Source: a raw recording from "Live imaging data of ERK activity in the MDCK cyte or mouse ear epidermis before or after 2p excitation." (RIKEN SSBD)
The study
The authors use 2paRAF, a two-photon-responsive optogenetic RAF1 switch (CRY2 fused to mTagBFP2). Light recruits RAF1 to the plasma membrane, upstream of ERK. They image ERK activity in MDCK cysts, mouse organoids and living mouse ear epidermis, with or without the phorbol ester TPA.

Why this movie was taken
It is the follow-up recording of skin without TPA; baseline and activation scan are separate files. It shows the basal layer of a living mouse's ear epidermis expressing 2paRAF and a nuclear ERK FRET sensor (EKAREV-nls, inferred). About 40 s before frame 1, a full-width horizontal strip near the top (rows 50-89 of 512, 26 µm high) received 20 scans at 810 nm over 2.2 s. Left: sensor brightness (CFP + FRET). Right: FRET/CFP ratio as hue, blue (0.80 or less) through green (1.04) to red (1.28 or more), higher meaning more ERK activity; saturated pixels are grey. One plane, 880 nm imaging, 20 frames, 2 min apart, 0-38 min; each panel 339 µm wide. Smoothed, unregistered; channel identity inferred. Hue around large bright round structures (probably hair follicles) is unreliable.

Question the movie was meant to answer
Does ERK activity differ between the photoactivated strip and the rest of the field, and does it change over 38 min?

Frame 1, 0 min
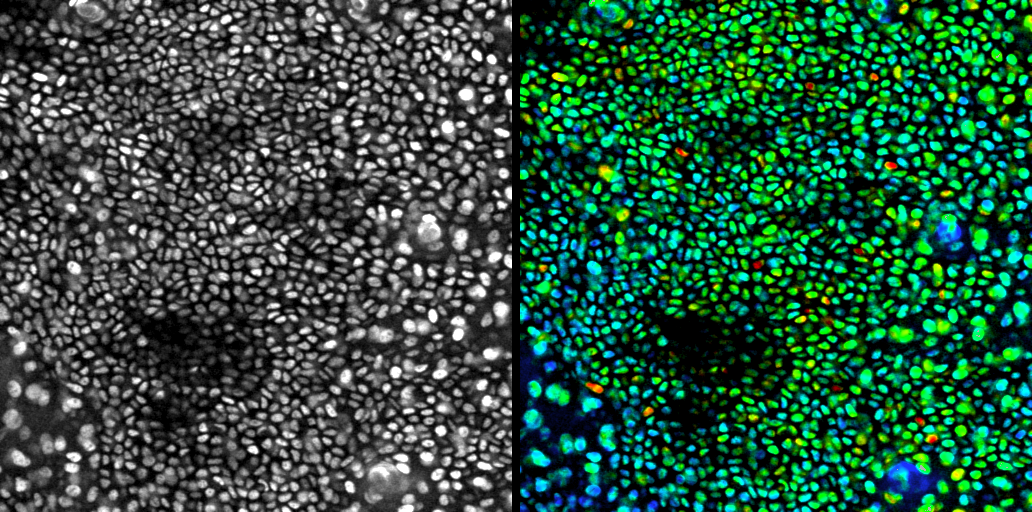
The basal layer of the mouse ear epidermis is a packed sheet of keratinocytes, the proliferating cells that renew the skin. Here their small, closely spaced nuclei carry the ERK sensor. The larger, rounder, sparser nuclei toward the edges probably belong to suprabasal cells, cut by a single plane through an undulating tissue, and the large round structures are probably hair follicles. Growth factor signals normally pass through RAS, RAF, MEK and ERK, and active ERK enters the nucleus, where it raises the FRET/CFP ratio. The experiment bypasses the receptors: light makes CRY2 carry RAF1 to the membrane, testing whether that alone, without TPA, can drive ERK.

About 40 s after the scan, ERK activity is mostly low to intermediate and varies from cell to cell. Nuclei in the strip resemble those just outside it, with no distinct band. Ratios look somewhat lower toward the lower left, but this difference does not follow the strip's borders. The cascade may simply need longer, since CRY2 is recruited within seconds but nuclear ERK typically takes minutes to respond. Scattered single nuclei with high ratios, many outside the strip, could be spontaneous ERK pulses, though dim or autofluorescent cells could look similar. Without the baseline, a small, early rise cannot be excluded.

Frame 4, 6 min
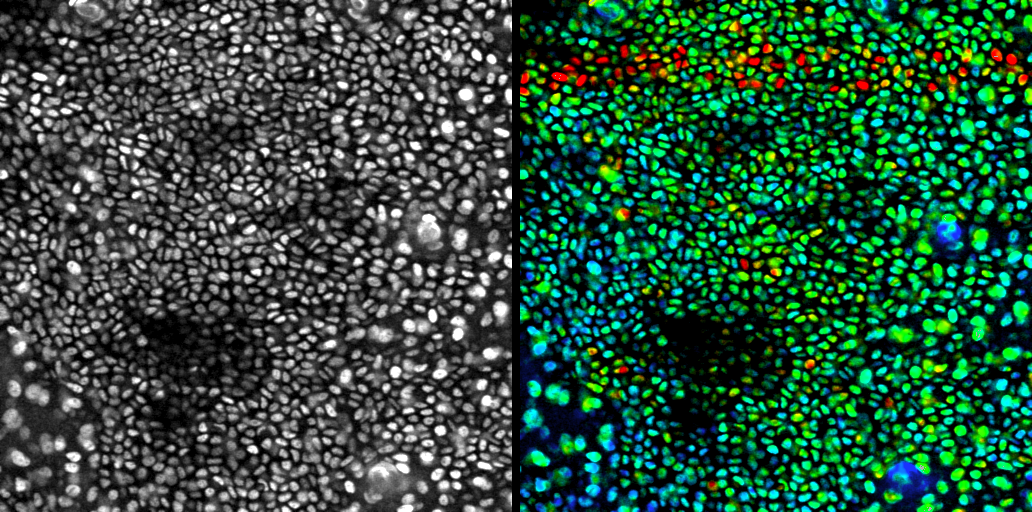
Light-recruited RAF1, without TPA, now probably drives ERK in the photoactivated keratinocytes. Scattered nuclei in the strip show higher ratios at 2 min, many reach the top of the scale by 4 min, and the response still strengthens slightly to 6 min, when nearly half of the strip nuclei stand at a level that only about 2% reach elsewhere. This supports the earlier idea of a delay: CRY2-RAF1 reaches the membrane within seconds (PMC3965503), but it must then activate MEK and ERK before nuclear ERK phosphorylates the sensor. The slowing of the rise probably reflects MEK output coming into balance with phosphatases, although saturation of the display could hide a further increase. Sensor brightness and nuclear positions barely change, and scan bleaching would have raised the ratio at once, so neither bleaching nor movement is a likely cause.

Low-ratio nuclei remain among strongly responding neighbours, perhaps because cells carry different amounts of 2paRAF or sit at different depths. Some nuclei within about 3 µm of the strip's upper border rise together with it, probably because part of each cell was scanned. Keratinocytes farther out do not join in, so activation has not visibly spread. In other work, mouse epidermal ERK activity can spread between cells through EGFR ligands (PMC4337632). Elsewhere, isolated nuclei rise or fall independently, consistent with spontaneous pulses.

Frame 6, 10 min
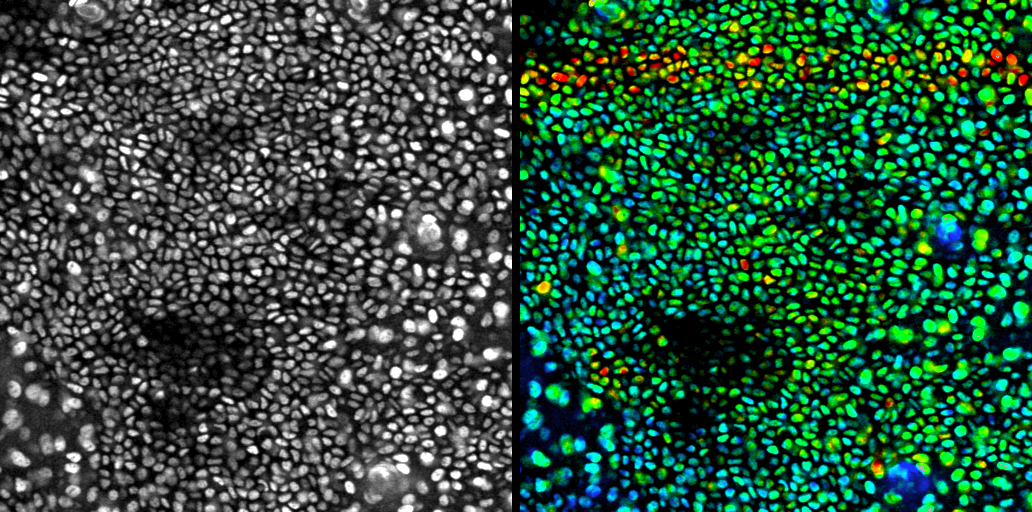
ERK activity is starting to fall in many photoactivated keratinocytes, though not in all. The band holds through 8 min, but by 10 min many nuclei that were at the top of the scale have slipped to intermediate-high ratios, and the strip still stands well above its surroundings. Cells near the right end lag behind: their average is still creeping up at 10 min while the rest decline. The balance between MEK output and phosphatases is therefore short-lived. With only a 2.2 s light pulse, CRY2-RAF1 probably leaves the membrane in the dark (half-life of about 5 min in cultured cells, PMC3965503), while phosphatases switch off MEK and ERK and reset the sensor. ERK's negative feedback on RAF could contribute. The cells change unevenly, perhaps because 2paRAF levels or light dose differ.

Keratinocytes beside the strip still show no coordinated rise, so there is no visible relay. Far from it, one nucleus stays high throughout, another rises by 8 min and remains raised, and a neighbour joins an already active cell near the lower left. These could be spontaneous events, some lasting several minutes.

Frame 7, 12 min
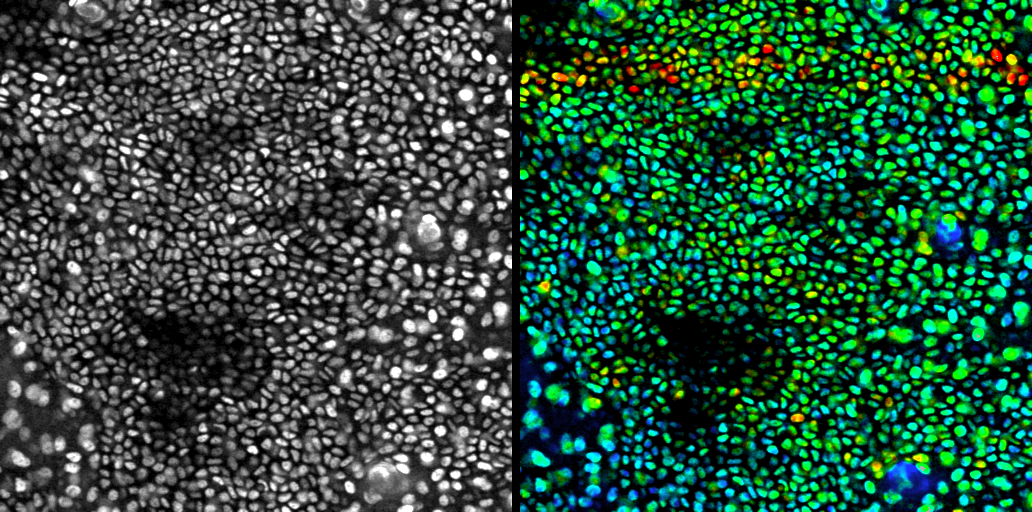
The photoactivated keratinocytes continue to lose ERK activity, which makes the fall suggested at 10 min more convincing. Fewer nuclei in the strip are at the top of the scale and more have intermediate ratios, yet the band remains clear. The decline is uneven: cells near the right end still hold their activity on average, and high-ratio nuclei persist beside cells that now resemble the unstimulated sheet.

Away from the strip, an isolated mid-field nucleus falls from the top of the scale to intermediate within 2 min, which looks like a spontaneous pulse ending, although a small focal shift could contribute. If so, phosphatases can reset the sensor within minutes, and the slower fall of the strip is probably set upstream, by lingering RAF1 at the membrane and continuing MEK activity. Near the lower left, the active pair drops while a third cell, about 11 µm from the second, rises. Keratinocytes bordering the strip show no coordinated rise as it fades, so there is still no sign of a relay from it.

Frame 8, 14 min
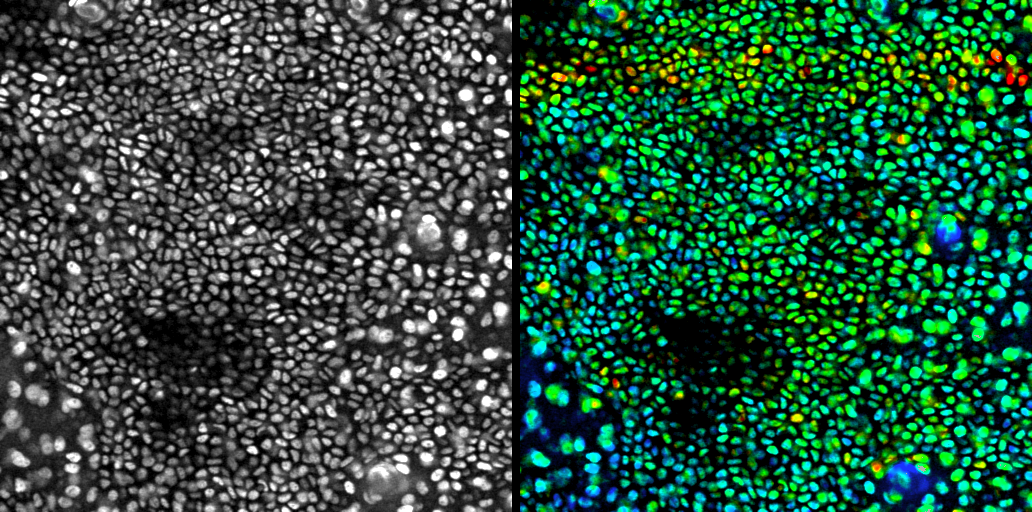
Photoactivated keratinocytes keep losing ERK activity, and the band is now breaking up into scattered cells. More nuclei in the strip have slipped from high to intermediate ratios, leaving fewer at the top of the scale. A small group near the right end remains strongly active. These cells reached their peak later than the rest, so they may simply be behind in the same cycle; they may also carry more 2paRAF or have weaker phosphatase activity. Each cell probably crosses back toward baseline at its own time as RAF1 leaves the membrane.

Below the strip, a single nucleus rises from intermediate to high within 2 min while its immediate neighbours stay low, as expected of a spontaneous pulse. Near the lower left, the third cell reaches its peak as the first two fade. Three adjacent cells, about 11 µm apart, have now peaked in turn at 4-6, 8-10 and 14 min, a pace of roughly 2-3 µm/min. Radial ERK waves in mouse epidermis move at about 1.5 µm/min and depend on EGFR (PMC4337632), so this may be a very small relay, although three cells could also coincide by chance. Bordering keratinocytes still show no clear coordinated response.

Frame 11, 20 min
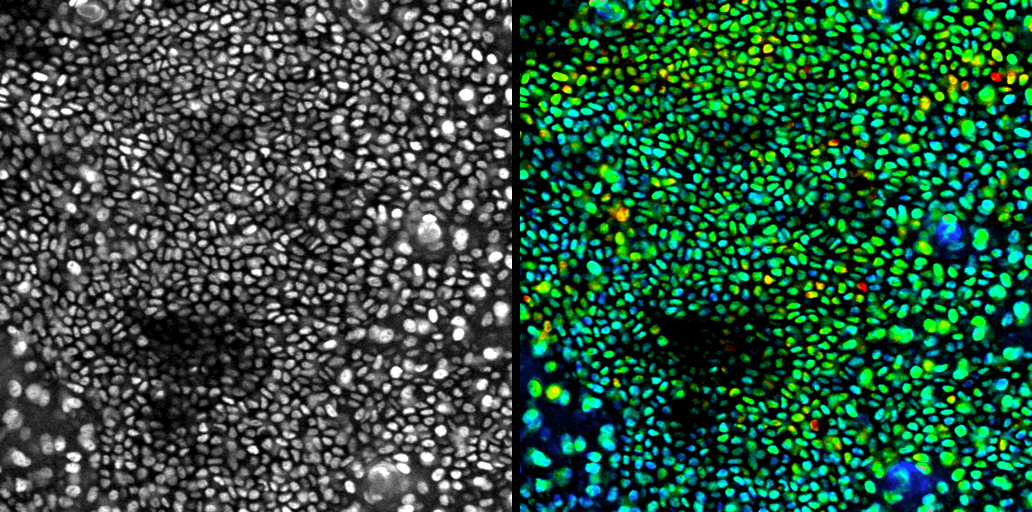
The photoactivated keratinocytes have now lost most of their extra ERK activity. By 20 min few strip nuclei remain high, mainly near the right end, and the rest are intermediate, only slightly above the cells outside. The excess over the unstimulated sheet peaked at 6-8 min and is down to a little over a third by 20 min. This fits RAF1 leaving the membrane with no receptor input to sustain it, although negative feedback could also shorten the response. Nuclear positions and sensor brightness stay stable, so cell loss or bleaching is unlikely to explain the fall. Near the right end, one nucleus just outside the strip's lower border rises from 14 min and peaks at 16-18 min, beside strip cells that had been active since 4 min. It may be responding to them, but no row of border cells joins it.

Meanwhile, unstimulated cells far below the strip pulse in small groups. In one cluster, several nuclei rise by 16 min; a round one reaches the top of the scale at 18 min and starts to drop at 20 min. In mid-field, a single nucleus rises first, then others near it, the farthest, about 35 µm away, peaking 4 min later. That is several times faster than the 1.5 µm/min of EGFR-dependent waves in mouse epidermis (PMC4337632), so shared local conditions or coincidence explain this group better than a cell-by-cell relay. Neither group connects visibly to the strip.

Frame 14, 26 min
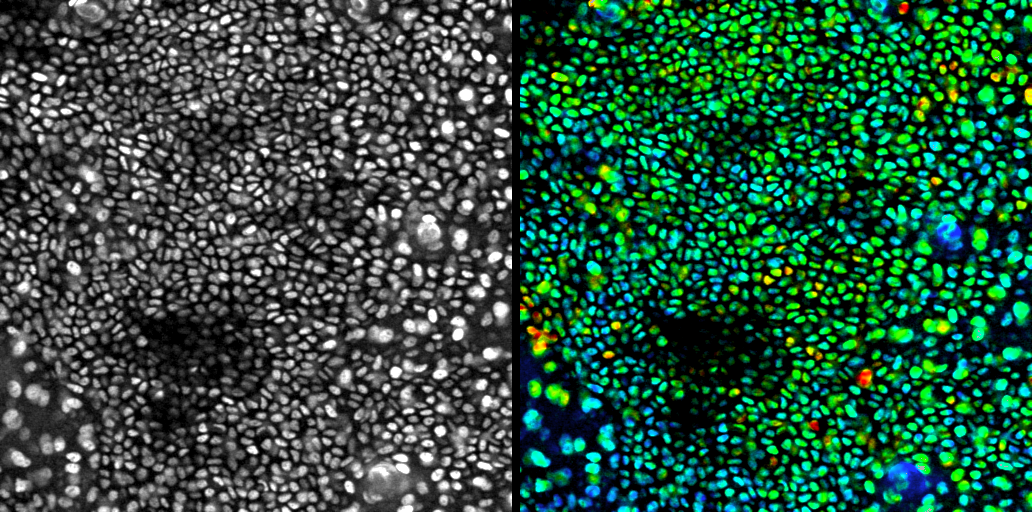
The photoactivated keratinocytes have almost completed their return toward the unstimulated state. By 26 min most strip nuclei have low-to-intermediate ratios and the band barely stands out, with about a tenth of its peak excess left, so a 2.2 s pulse produced a single, reversible ERK response. Some cells near the right end stay raised, but individual nuclei there rise and fall out of step. One strip nucleus that had not responded in the first 18 min reaches the top of the scale at 22-24 min, which a light-driven response cannot easily explain. Outside the lower border, a second cell peaks at 22-24 min, about 11 µm beyond the one that peaked at 16-18 min. This pace, near 2 µm/min, would suit a small outward relay through EGFR ligands, but two cells are too few to exclude spontaneous pulses.

Unstimulated skin remains active. In mid-field, the nucleus that peaked at 20 min declines; farther left, another climbs to a peak at 24 min and falls as its neighbour rises. Below them, a large round nucleus goes from intermediate to the top of the scale between 22 and 26 min. A group at the left edge intensifies while another, higher on that side, fades. Local EGFR-ligand signalling could link neighbours, but these scattered timings show no wave from the strip as a whole.

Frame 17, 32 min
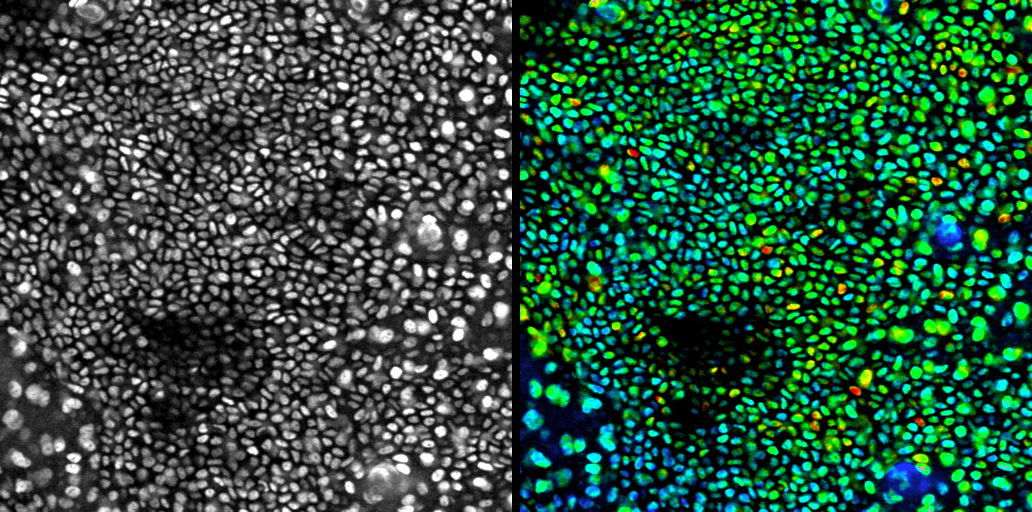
The photoactivated keratinocytes now blend into the unstimulated sheet: by 32 min no band follows the strip's borders, and the raised group near its right end has thinned to a few nuclei, one of them an early responder that has risen a second time. RAF1 output has therefore probably fallen to a level that phosphatases fully offset, leaving these cells to ordinary, local control of ERK.

Elsewhere, pulsing continues and its sites move. The large round nucleus that peaked at 26 min falls steadily to intermediate-high, and by 32 min a smaller nucleus beside it is at the top of the scale. In mid-field, one cell declines after 30 min while another, about 20 µm away, climbs to a peak at 32 min. The active group at the left edge fades over the whole interval. The first pair, being direct neighbours, fits short-range signalling, perhaps through EGFR ligands; the second is a cell or two apart, and coincidence is possible among so many pulsing cells. About 60 µm below the strip, on the right, a few nuclei rise from 28 min; they are scattered and late, so they do not look like a wave from it.

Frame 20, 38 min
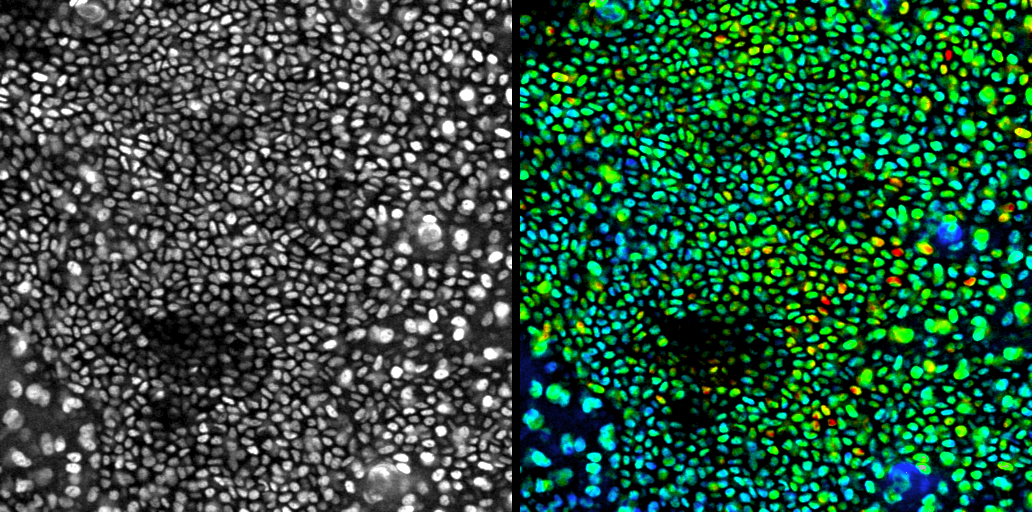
The photoactivated keratinocytes stay back in the unstimulated range, with no band along the strip's borders through 38 min. One nucleus near the strip's right end reaches the top of the scale by 36 min and holds. Because its strip neighbours do not follow, this is probably a spontaneous pulse.

Unstimulated keratinocytes pulse more often now: about 3% of nuclei away from the strip have clearly raised ratios at 36-38 min, roughly twice the share at 10-20 min, with many right of centre. There, about 130-150 µm below the strip, a small group activates in turn. One nucleus peaks at 34-36 min and then dips, another about 28 µm away rises by 34 min, a cell between them reaches the top by 36 min, and the next one rises by 38 min. Activity thus fills in between two early cells rather than moving one way from a single source. A short-range relay, perhaps of EGFR ligands, could do this, but so could a patch of cells that share a raised chance of pulsing. Lower down, the large round nucleus and its smaller partner keep falling, while a nearby pair peaks at 34-36 min.

So the light pulse, probably through RAF1, gave a transient ERK response largely confined to the strip, which peaked within minutes and faded over about half an hour, while local pulsing continued elsewhere.

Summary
Basal keratinocytes of the mouse ear epidermis normally activate ERK through growth factor receptors, RAS, RAF and MEK. In this experiment, light bypasses the receptors by carrying RAF1 to the membrane, and a nuclear sensor reports the resulting ERK activity. About 40 s after the scan (0 min), photoactivated cells resemble their neighbours. ERK activity rises from 2 min and peaks at 6-8 min, a delay that fits signal passage through MEK to the nucleus; cells near the strip's right end peak a few minutes later. Activity is falling in most of the strip by 10 min, breaks up into scattered cells at 14 min, barely stands out at 26 min and no longer follows the strip at 32-38 min. RAF1 probably leaves the membrane as CRY2 reverts in the dark, while phosphatases reset MEK and ERK; negative feedback could contribute. In cultured cells, CRY2-RAF1 leaves the membrane with a half-life of about 5 min and ERK phosphorylation falls to about a tenth after 30 min of darkness (PMC3965503), a similar course. Apart from cells touching the upper border, bordering keratinocytes show no coordinated response. Throughout, unstimulated cells pulse singly or in small groups, while nuclear positions and sensor brightness stay largely stable.

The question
Yes to both parts: ERK activity is higher in the photoactivated strip than elsewhere, and the difference is temporary. The strip is indistinct at 0 min, strongest at 6-8 min, still clear at 10 and 14 min, at a little over a third of its peak excess by 20 min, weak by 26 min and gone by 32-38 min. The movie answers clearly for timing and location, but only partly for cause and size. The band's match to the scanned area strongly suggests a light effect, and the delayed, reversible rise argues against bleaching. However, this file contains no baseline and no control lacking 2paRAF, so a direct effect of the scan is not excluded. The capped ratio scale may hide the true peak, and only one field is shown.

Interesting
1. Strongly activated strip cells do not recruit a front of neighbours, whereas in the companion TPA-treated skin the raised zone widens to both sides of the strip by about 10 min. RAF1-driven ERK may not release enough EGFR ligand here, or bordering cells may be unresponsive without TPA. The lack of a front is fairly certain. A possible exception is two cells outside the right end of the lower border that peak at 16-18 and 22-24 min. Repeat with EGFR or ligand-shedding inhibitors, and in several animals with and without TPA.

2. Unstimulated cells sometimes peak beside one another in turn, as in three adjacent cells at 4-14 min. Across the field, nuclei within 15 µm peak within 6 min of each other somewhat more often than when their times are shuffled, but the excess is modest, so relay and shared local state both remain possible. Photoactivated neighbours also respond and recover unevenly, perhaps through differences in 2paRAF level, phosphatase activity or cell-cycle stage. Compare each cell's response with its mTagBFP2 signal and a cell-cycle reporter, using z-stacks to control for depth.

3. Raised cells become more numerous right of centre, well below the strip: about 9% of nuclei there at 38 min against about 1% at 10 min. The rise is clear in this field, but its cause is unknown. Local tissue state, or repeated imaging, could raise pulsing; ratios also drift upward in the TPA-treated baseline recording, where no strip was photoactivated. Count pulses by region in longer recordings, with unscanned and less frequently imaged skin as controls.

